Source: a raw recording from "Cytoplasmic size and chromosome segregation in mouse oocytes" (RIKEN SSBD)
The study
The authors artificially halve or double the cytoplasm of mouse oocytes, film them through meiosis I alongside controls, and test whether cytoplasmic size affects the acentrosomal spindle, chromosome alignment and the timing of anaphase.

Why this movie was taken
It is one of many recordings made to compare oocytes of different cytoplasmic size. Whether this oocyte is halved, doubled or a control was not recorded, nor was its stage at the first frame. Left panel: confocal fluorescence, maximum projection of 11 planes 4 µm apart; green (EGFP) is probably spindle microtubules and magenta (mCherry) probably chromosomes, both inferred because the archive names no markers. Right panel: transmitted light, middle plane only. Each panel covers 53 µm (0.119 µm per pixel). 200 frames, about 5.03 min apart, 0 to 1000 min; 16 are missing and black. Whole-field jumps are probably the microscope re-centring. Images are smoothed, gamma 0.8, with fixed contrast per channel and uncorrected bleaching. Depth is lost in the projection, and the recording was not selected, so it may be uneventful.

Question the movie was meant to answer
How do the spindle and chromosomes behave over time in this oocyte, for comparison with oocytes of other cytoplasmic sizes?

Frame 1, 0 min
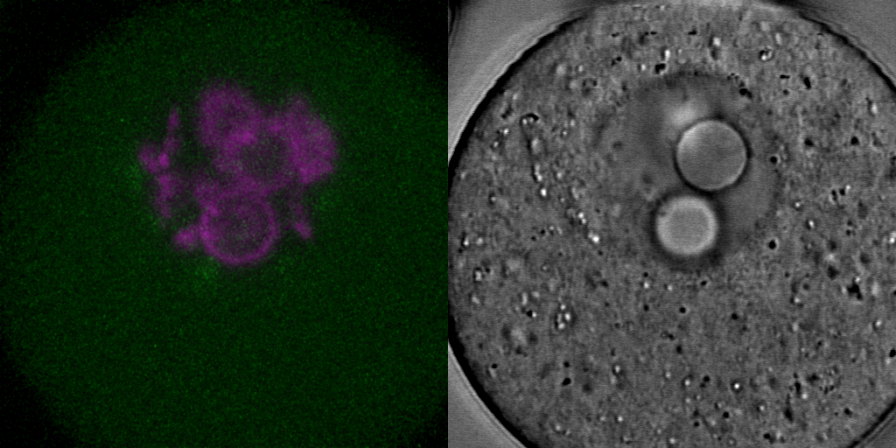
This is a mouse oocyte, held in prophase I with its nucleus, the germinal vesicle, intact. When the arrest lifts, the envelope breaks down and the paired homologs condense. Without centrosomes, many microtubule-organizing centres and chromosome-dependent nucleation build a spindle that sorts itself into two poles. Anaphase I then waits until the spindle checkpoint allows APC/C activation, and one set of homologs leaves in a small polar body. The experiment asks whether the amount of cytoplasm, and so the supply and dilution of its components, alters spindle size, alignment and anaphase timing.

Meiosis has not visibly resumed. The germinal vesicle is still a smooth, granule-free compartment holding two sharp nucleoli, with a blurred body that is probably a third out of focus. Probable chromatin rings the nucleoli, as in many fully grown oocytes, and forms threads and clumps toward the nuclear edge. The presumed microtubule reporter is diffuse in the cytoplasm and weaker in the nuclear interior, suggesting a working envelope barrier. Faint patches beside the nucleus may be organizing centres; there is no spindle. The cell outline suggests a diameter of roughly 57 µm, against 70–80 µm for typical oocytes, so this may be a halved oocyte, but one plane cannot establish that.

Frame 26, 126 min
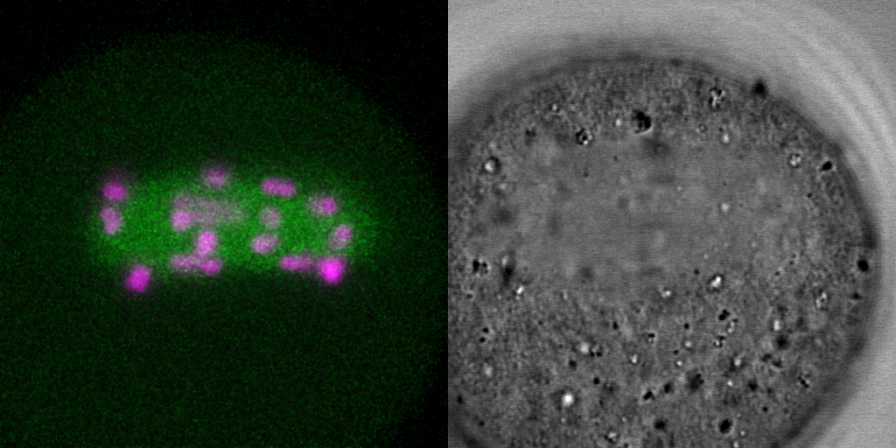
The oocyte has resumed meiosis and built an elongated, two-ended spindle before its chromosomes have aligned. The germinal vesicle and its nucleoli were still present at 15 min, although the vesicle's outline had become irregular, and both had gone by 25 min. Envelope breakdown therefore falls between 15 and 25 min, probably driven by CDK1–cyclin B. The condensing chromatin still outlined the former nucleolar spaces at 25 min and had drawn into a compact cluster around weak microtubule signal by 40 min.

By 60 min microtubules had accumulated strongly among the chromosomes, consistent with chromosome-driven nucleation plus merging organizing centres. The mass then lengthened steadily to about 35 µm and cleared granules from the surrounding cytoplasm. Kinesin-5 probably drives this by sliding antiparallel microtubules apart, as it does in other mouse oocytes [PMC12457643]. Its broad ends suggest loosely focused poles.

Elongation scattered the bivalents along the spindle, with several at its ends or edges. Some now lie parallel to its axis, perhaps from opposing pulls, but there is no metaphase plate. This is prometaphase I; in mouse oocytes generally, stable kinetochore attachments come hours later.

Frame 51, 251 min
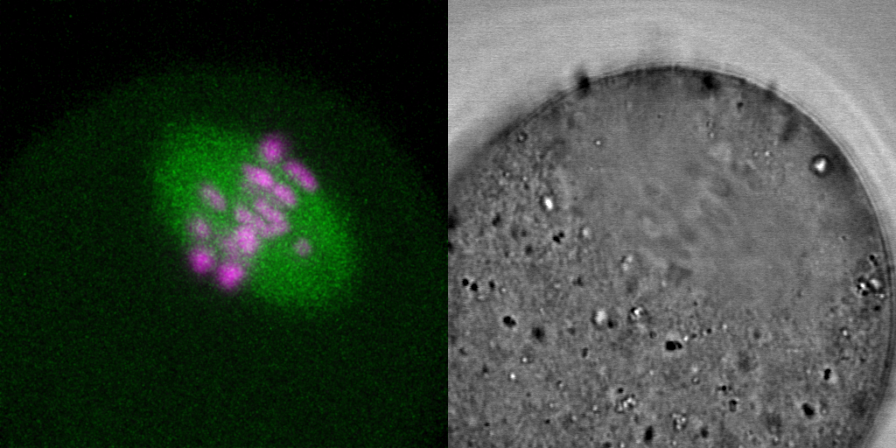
The oocyte is drawing its bivalents toward the spindle equator, moving from prometaphase toward metaphase I roughly 3.8 h after envelope breakdown. At 166 min they were still strung along the spindle. By 231 min most had gathered near the middle, and they now form a ragged band across a barrel-shaped spindle. Many lie nearly parallel to its long axis, as expected if homologs are being pulled toward opposite poles, although kinetochore attachments cannot be seen. Chromokinesins and CENP-E may help move them inward, while Aurora kinases release faulty attachments.

Alignment is incomplete: at least one body lies off the band in each half of the spindle. Such bivalents could help keep the checkpoint active, and no homologs have separated.

The spindle kept elongating until about 141–151 min, when it reached roughly 37 µm, then shortened as the bivalents moved inward. It is now near 30 µm long in projection and wider, about 16–18 µm, though tilt could contribute. Its axis has turned markedly, through spindle or whole-oocyte rotation. It remains off-centre, without clear migration toward the cortex.

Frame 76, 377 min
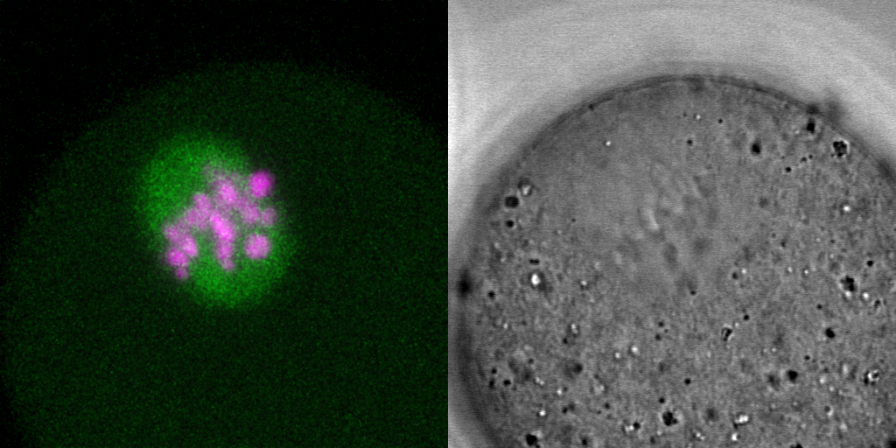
The oocyte is holding in late prometaphase or metaphase I, about 5.9 h after envelope breakdown, and no anaphase has begun. By 271 min the outlying bivalents had joined a compact equatorial band, most of them nearly parallel to the spindle axis, as expected for homologs under opposing pulls. The band then broadened by 312 min, narrowed at 337 min and spread again, without splitting into two sets.

Spindle tilt could explain much of this: the plate is seen more obliquely, many bivalents look rounder, as if nearer end-on, and the spindle's projected length falls from about 30 to 23–24 µm. Real oscillation or re-orientation of individual bivalents is also possible, and true spindle shortening cannot be excluded.

Intact bivalents imply that cohesin still holds the homologs together, probably because APC/C has not yet activated separase, whether from checkpoint signalling or slow cyclin B and securin loss. The spindle remains off-centre, with no clear cortical migration.

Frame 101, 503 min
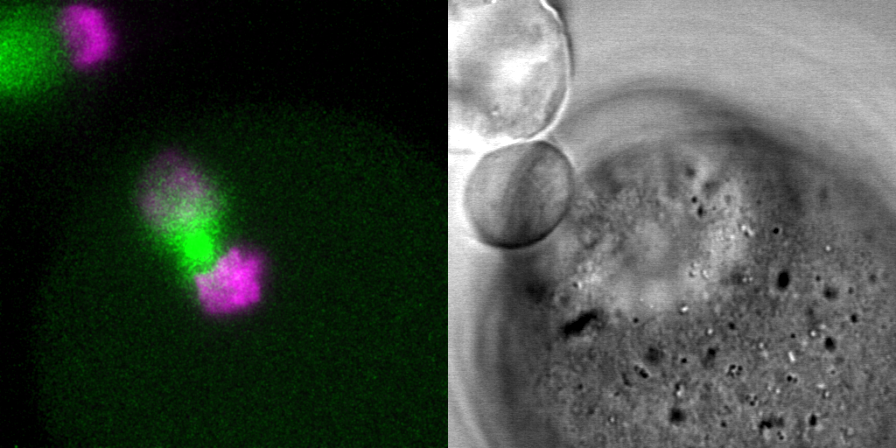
The oocyte completes anaphase I and is now closing off its first polar body. The bivalents held an equatorial plate through 452 min. At 457 min the band looked broader, with more separate bodies, which could be the first parting of homologs or a tilt. By 462 min two sets lay about 12 µm apart, placing anaphase onset at 452–462 min, roughly 7.1–7.5 h after envelope breakdown. APC/C probably destroyed securin and cyclin B, freeing separase to cut arm cohesin, while protected centromeric cohesin normally keeps sisters paired.

At 462 min the cortex bulged, with folds radiating over the spindle, and by 472 min it had thrown out several rounded protrusions, presumably from actomyosin contraction. Microtubule signal concentrated between the sets by 482 min and narrowed to a bright knot by 503 min, as expected when a cytokinetic ring squeezes the central spindle into a midbody. Both sets became compact masses without a visible bridge. The fainter one is probably in a polar body outside the middle plane; the small sphere beside the oocyte, left from the protrusions, lacks chromosome signal.

At 417 min the plate lay edge-on yet the spindle measured about 25 µm, so its earlier shortening was probably partly real.

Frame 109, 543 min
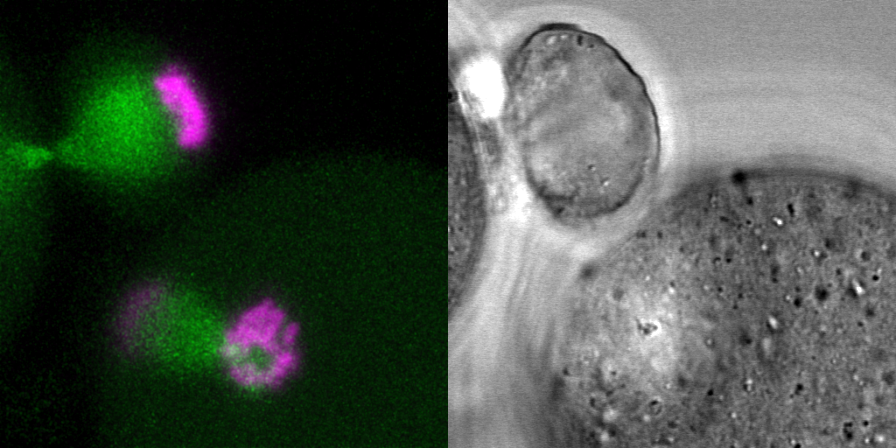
The oocyte is leaving anaphase I and probably starting to build its meiosis II spindle. The microtubule knot between the sets was still bright at 508 min, tapered toward the retained chromosomes by 528 min, and is gone by 543 min, leaving diffuse signal on the polar-body side. The central spindle is probably disassembling, though abscission cannot be seen and tilt may contribute.

The retained chromosomes stayed a compact mass until 528 min, then opened by 538 min into a ring about 9 µm across, with separate arms and weak microtubule signal in its centre. They remain condensed, with no visible nucleus. In mouse oocytes generally, CDK1–cyclin B activity recovers without an interphase, letting chromatin nucleate new microtubules.

The other set fades and blurs, more likely by leaving the imaged depth than by degrading. A neighbouring oocyte is in telophase I too: its microtubules fan from a midbody-like neck toward a chromosome plate at the far side of its polar body.

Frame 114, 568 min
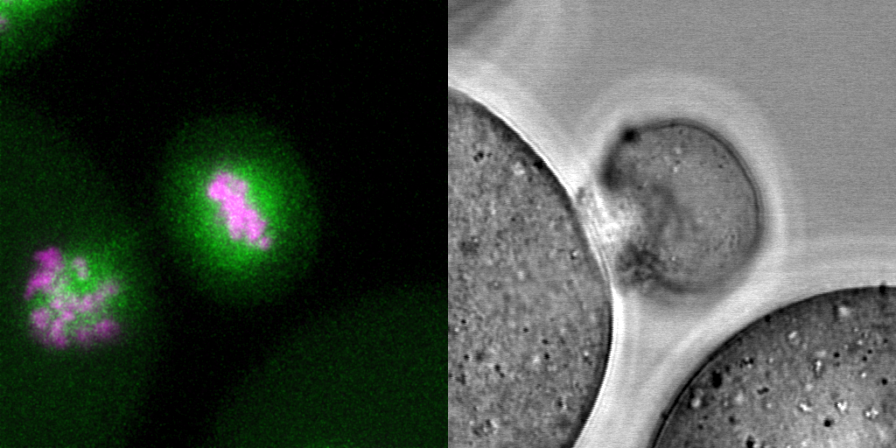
Both oocytes appear to be passing from telophase I into meiosis II without decondensing their chromosomes. The oocyte followed so far keeps an open ring of separate chromosomes through 558 min. By 563 min brighter microtubule signal lies among and beside them, supporting early meiosis II spindle assembly, but by 568 min they have left the imaged area.

In the neighbour, the microtubule neck fades between 548 and 558 min and is gone by 563 min, so its central spindle is probably disassembling or separating at abscission. Its retained chromosomes, now in view, scatter over a microtubule mass about 11 µm across, with no aligned plate.

Its polar-body chromosomes leave the far cortex after 548 min, loosen at 558 min, and by 563–568 min form an irregular central band with microtubules on both sides. The polar body is probably building its own spindle, since CDK1 activity may also recover there, although no poles are resolved and rotation could contribute.

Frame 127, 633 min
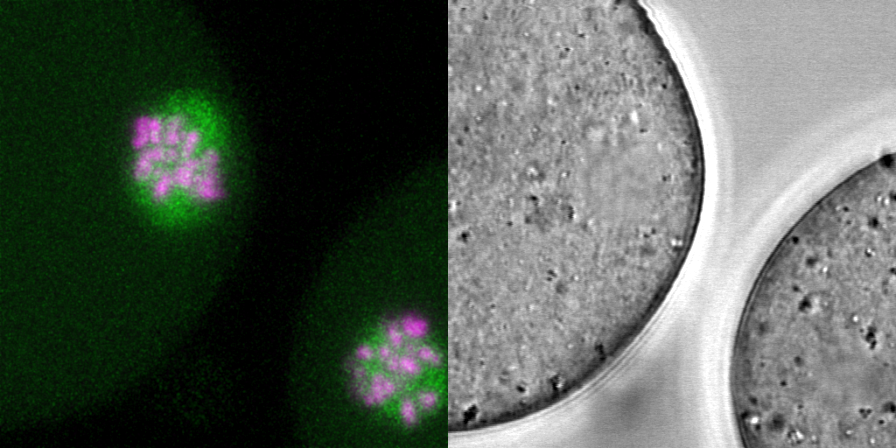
The neighbour is organising its retained chromosomes on a meiosis II spindle. Unbroken cell outlines show that the view has passed to this oocyte, while the one first followed slid to the field's edge after 563 min. At 588–623 min the neighbour's chromosomes spread as separate short bodies, roughly the 20 expected, in a disc about 11–12 µm across with microtubules between them. Their near-radial arrangement suggests a spindle seen close to end-on. By 633 min they form a broad, ragged band with microtubules on two opposite sides, about 17 µm in all, so the spindle has probably tilted toward a side view; whether alignment also improved is unclear. It lies just beneath the cortex, in a granule-cleared zone, where actin probably holds it.

The polar body's band loosens at 573–578 min and becomes a dimmer, ring-like scatter by 588 min, while the polar body drifts out of the middle plane and then leaves view. Its chromosomes may have lost alignment or turned end-on, so a stable spindle there remains unproven.

The first oocyte, which looks slightly smaller, comes back into view from about 623 min. By 633 min it shows similarly separate chromosomes among microtubules. In mouse eggs generally, Emi2 restrains APC/C and imposes metaphase II arrest; neither oocyte shows sisters separating.

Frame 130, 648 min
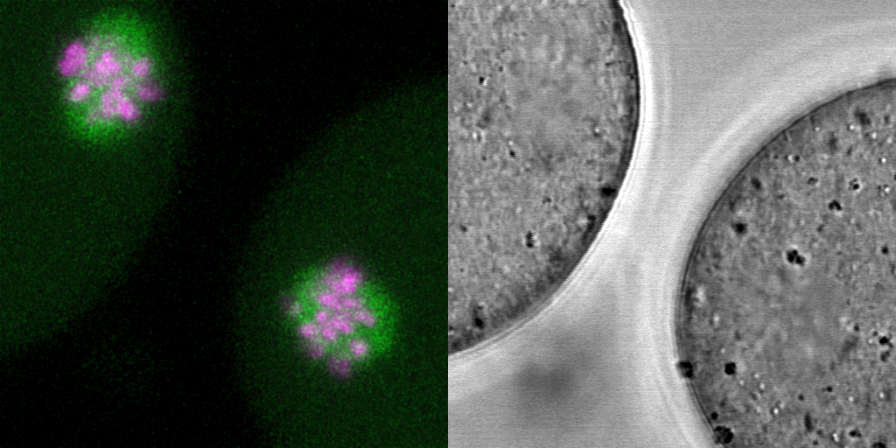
Both oocytes are still organising their meiosis II spindles, about 3 h after anaphase I in the first one followed, and neither has a settled metaphase plate. The change is clearest in the first oocyte, the slightly smaller of the two: its chromosomes were scattered through a disc of microtubules at 633 min, but by 648 min most lie in a broad, ragged band about 13 µm long with microtubules on both flanks. Its spindle is probably becoming bipolar, with sister kinetochores starting to be pulled toward opposite ends, although a disc turning from end-on toward side view would look similar. One faint body remains outside the band, on the microtubule flank nearer the cortex.

In the neighbour, microtubules still cap two opposite sides over about 16–17 µm, but the band that looked tighter at 638 min is looser and patchier at 648 min. Its chromosomes may still be adjusting their attachments, or the spindle has tilted. No sisters separate in either oocyte, as expected this early in meiosis II.

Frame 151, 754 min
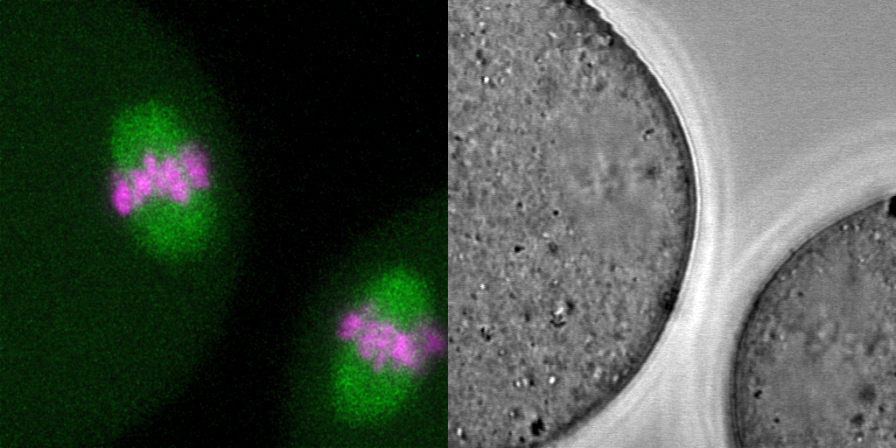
Both oocytes have reached metaphase II with clearly bipolar spindles, about 5 h after anaphase I in the first one followed. From 663 to 704 min each oocyte's chromosomes mostly lay as separate bodies spread over a disc of microtubules about 12–13 µm across, which now looks like a plate seen nearly end-on. The first oocyte shows microtubule domes at two ends by 719 min, the neighbour by 734 min. By 754 min each carries a ragged plate edge-on across a barrel roughly 20 µm long.

Turning of the spindle or the whole oocyte probably explains much of this, though some tightening of the plate and spindle growth could contribute. The loose bands at 648 min therefore probably reflected tilt, at least partly, rather than a lack of alignment.

Each spindle now lies roughly parallel to the cortex and a few micrometres beneath it, as is typical of mouse eggs. Sisters remain together, consistent with the expected Emi2-dependent arrest.

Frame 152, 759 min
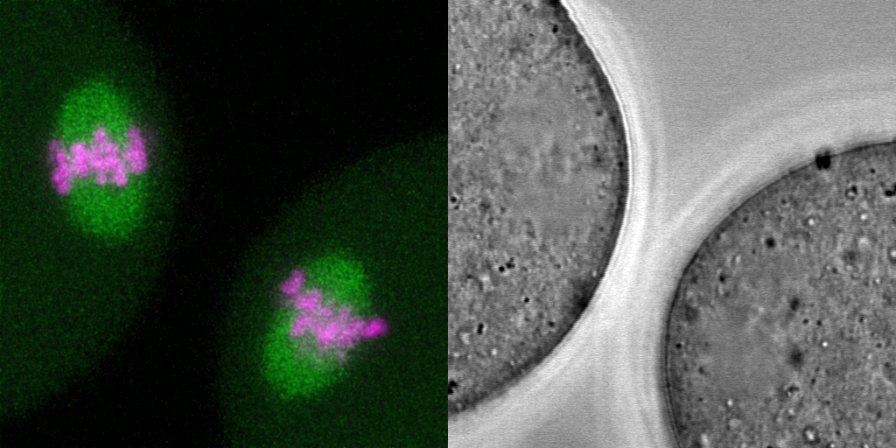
Both oocytes are holding metaphase II, and nothing in their meiotic state changes over these 5 min. Each spindle stays a bipolar barrel about 19–20 µm long, at much the same distance beneath its cortex. The joint displacement of both oocytes is the field being re-centred, not spindle migration.

The neighbour's spindle and plate turn together by about 8–9° and shift slightly along the cortex, while the plate stays squarely across the axis. That fits a small roll of the oocyte, or the spindle sliding beneath its cortex, with no rearrangement of the sister pairs. In the first oocyte the plate looks bent, with one end displaced toward the nearer pole by perhaps 2 µm. A slight turn of the spindle could explain much of this, although unequal pulls on individual sister pairs are possible. Its other end, previously cut off at the frame edge, projects past the microtubule barrel, as peripheral chromosomes can.

No sisters part and neither spindle elongates, so the expected arrest still holds, probably with centromeric cohesin intact and Emi2 restraining APC/C.

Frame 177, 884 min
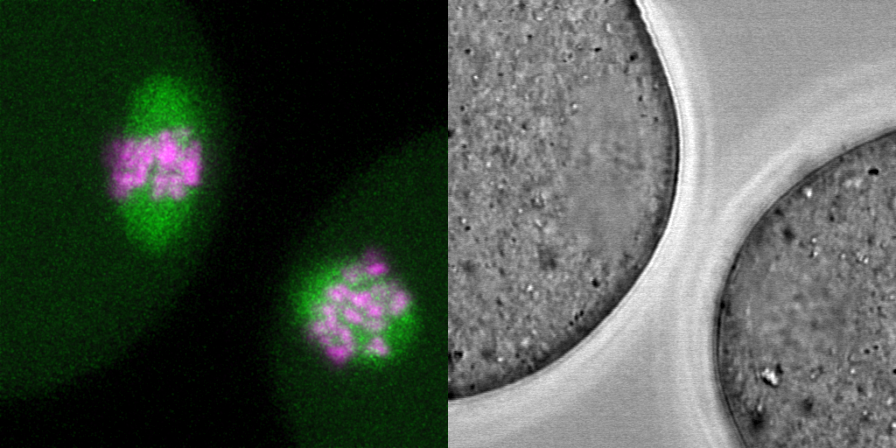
Both oocytes hold metaphase II, about 7 h after anaphase I in the first, and their intact spindles change orientation rather than stage. Between 759 and 799 min the neighbour's spindle travels about 40° around its cell, roughly 15 µm along the cortex, while its axis turns about 50° the same way and its length stays near 21 µm. It then shows its plate nearly face-on at 844 min, as a disc of separate chromosomes roughly 12 µm across, and by 884 min is again a side-on barrel, about 21 µm long. The first oocyte's spindle stays largely side-on through 824 min, then turns toward end-on by 864–884 min.

Because the spindles turn at different times, stage movement alone cannot explain this. Position and axis turning together fit an oocyte rolling with its spindle, or a spindle sliding along the cortical curve, better than a pivot in place; the later face-on turn could be either. Granule patterns change too, which fits rolling but also cytoplasmic streaming or a focus shift. Both spindles stay near the cortex, probably held there by actin.

The return to side view strengthens the reading of the earlier loose discs as tilted plates. No sisters separate, as expected in unfertilised eggs while Emi2 restrains APC/C.

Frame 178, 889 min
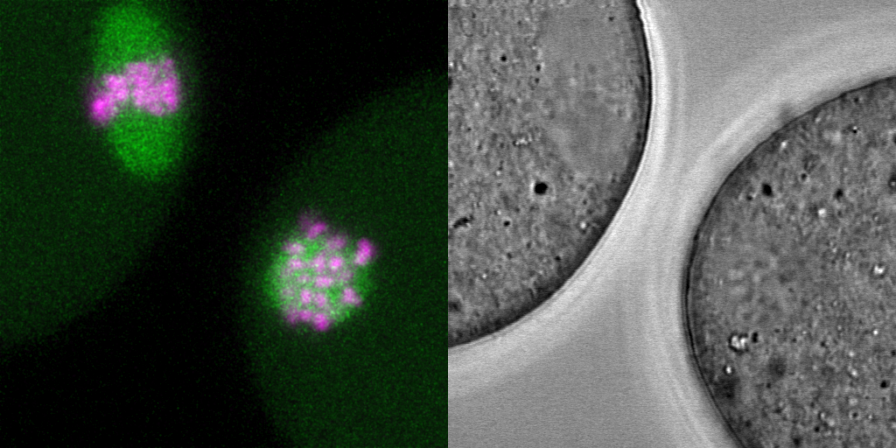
Both oocytes remain in metaphase II, and these 5 min bring a small turn of each spindle rather than a change of stage. After allowing for re-centring, the neighbour's spindle shifts roughly 3 µm along the cortex and its axis tips by about 10° in the same rotational sense. That pairing fits the oocyte rolling, or the spindle sliding along the cortical curve, better than a pivot in place. The spindle is still about 21 µm long. The inner end of its plate sags toward one pole by about 2 µm; rotation accounts for about half of this, and the rest could be uneven pulls or projection.

The first oocyte's spindle turns closer to end-on. Its sister pairs spread as separate bodies over a disc about 12–13 µm across, with microtubules among them and several at the rim. This is the expected face of a metaphase II plate, not a loss of alignment. No sisters part, so the arrest appears intact.

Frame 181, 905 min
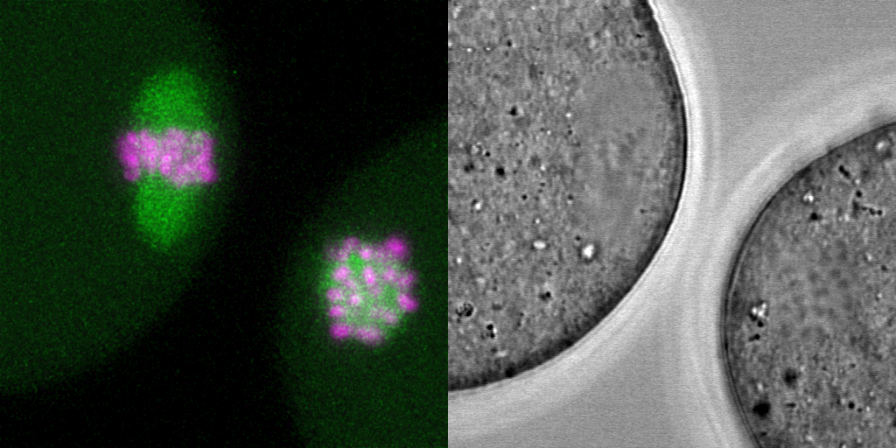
Both oocytes remain in metaphase II, and their spindles turn without changing stage. The neighbour's spindle reverses its earlier tip by about 10° between 889 and 894 min, then holds that angle, still a barrel about 21–22 µm long with its plate's outer end 2–3 µm from the cell edge. The sag at the plate's inner end disappears over the same interval, leaving the sister pairs squarely across the axis by 905 min. That favours a view effect or a brief shift over lasting misalignment.

The first oocyte's spindle rocks: by 894 min microtubules show on two flanks of an oblique plate, then by 899–905 min it is nearly end-on again, with about 20 separate bodies over roughly 11 by 13 µm. Matching speckles in its granule-free zone in transmitted light place the plate near the middle plane. Rolling or spindle pivoting could each explain this. No sisters separate, as expected under Emi2 arrest.

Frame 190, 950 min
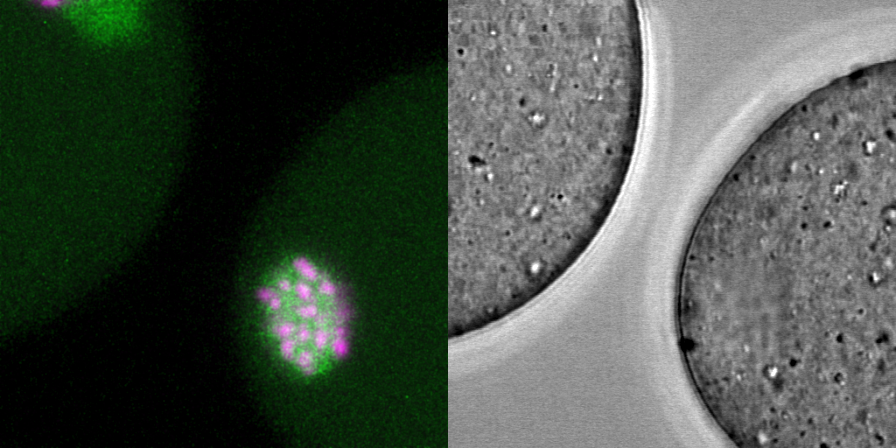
Both oocytes are probably still held at metaphase II, about 8 h after anaphase I in the first, while their spindles keep changing orientation. The neighbour's spindle shows its plate obliquely at 920 min and is side-on again at 925 min. Its axis tips about 30° by 935 min, then rights itself partway by 945 min. Between 945 and 950 min the visible pole moves roughly 8–9 µm along the cortex, after allowing for re-centring, carrying most of the spindle out of view. Such a fast shift fits the oocyte rolling better than active spindle migration, although the partial reversal, with little movement along the cortex, suggests some pivoting too.

The first oocyte's roughly 20 sister pairs remain spread in a near face-on disc through 945 min; by 950 min it narrows to about 11 by 14 µm, probably by tilting. That view would hide early separation along the axis, so the neighbour's single plate at 945 min is the stronger evidence for continued arrest, at least in that oocyte.

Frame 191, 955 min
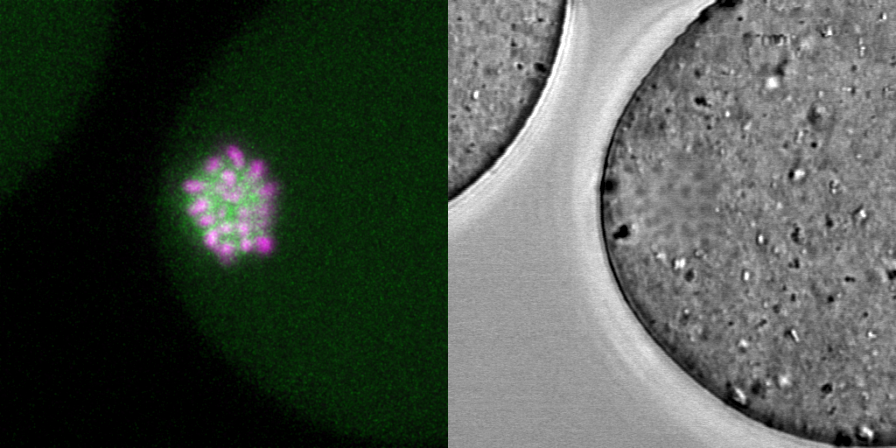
The first oocyte is probably still holding metaphase II, and its spindle turns slightly closer to end-on without changing stage. The microtubule tuft beyond one end of the plate at 950 min has gone. Most chromosomes now lie near the rim, several with their long axes pointing outward, around a centre rich in microtubules. This fits kinetochores held within the spindle while arms are pushed or left outside it, although the pairs' kinetochores cannot be seen.

The plate keeps its size, about 11 by 14 µm, and lies 3–4 µm from the cortex as before, so the large displacement is re-centring. Chromosome-like speckles are sharper in the granule-free zone, suggesting that the plate has turned or shifted into the middle plane. Because the plate stays oval in this view, tilt may not fully explain its shape at 950 min.

The neighbour's spindle is out of view, and a face-on plate can hide early sister separation, so continued arrest is inferred for both.

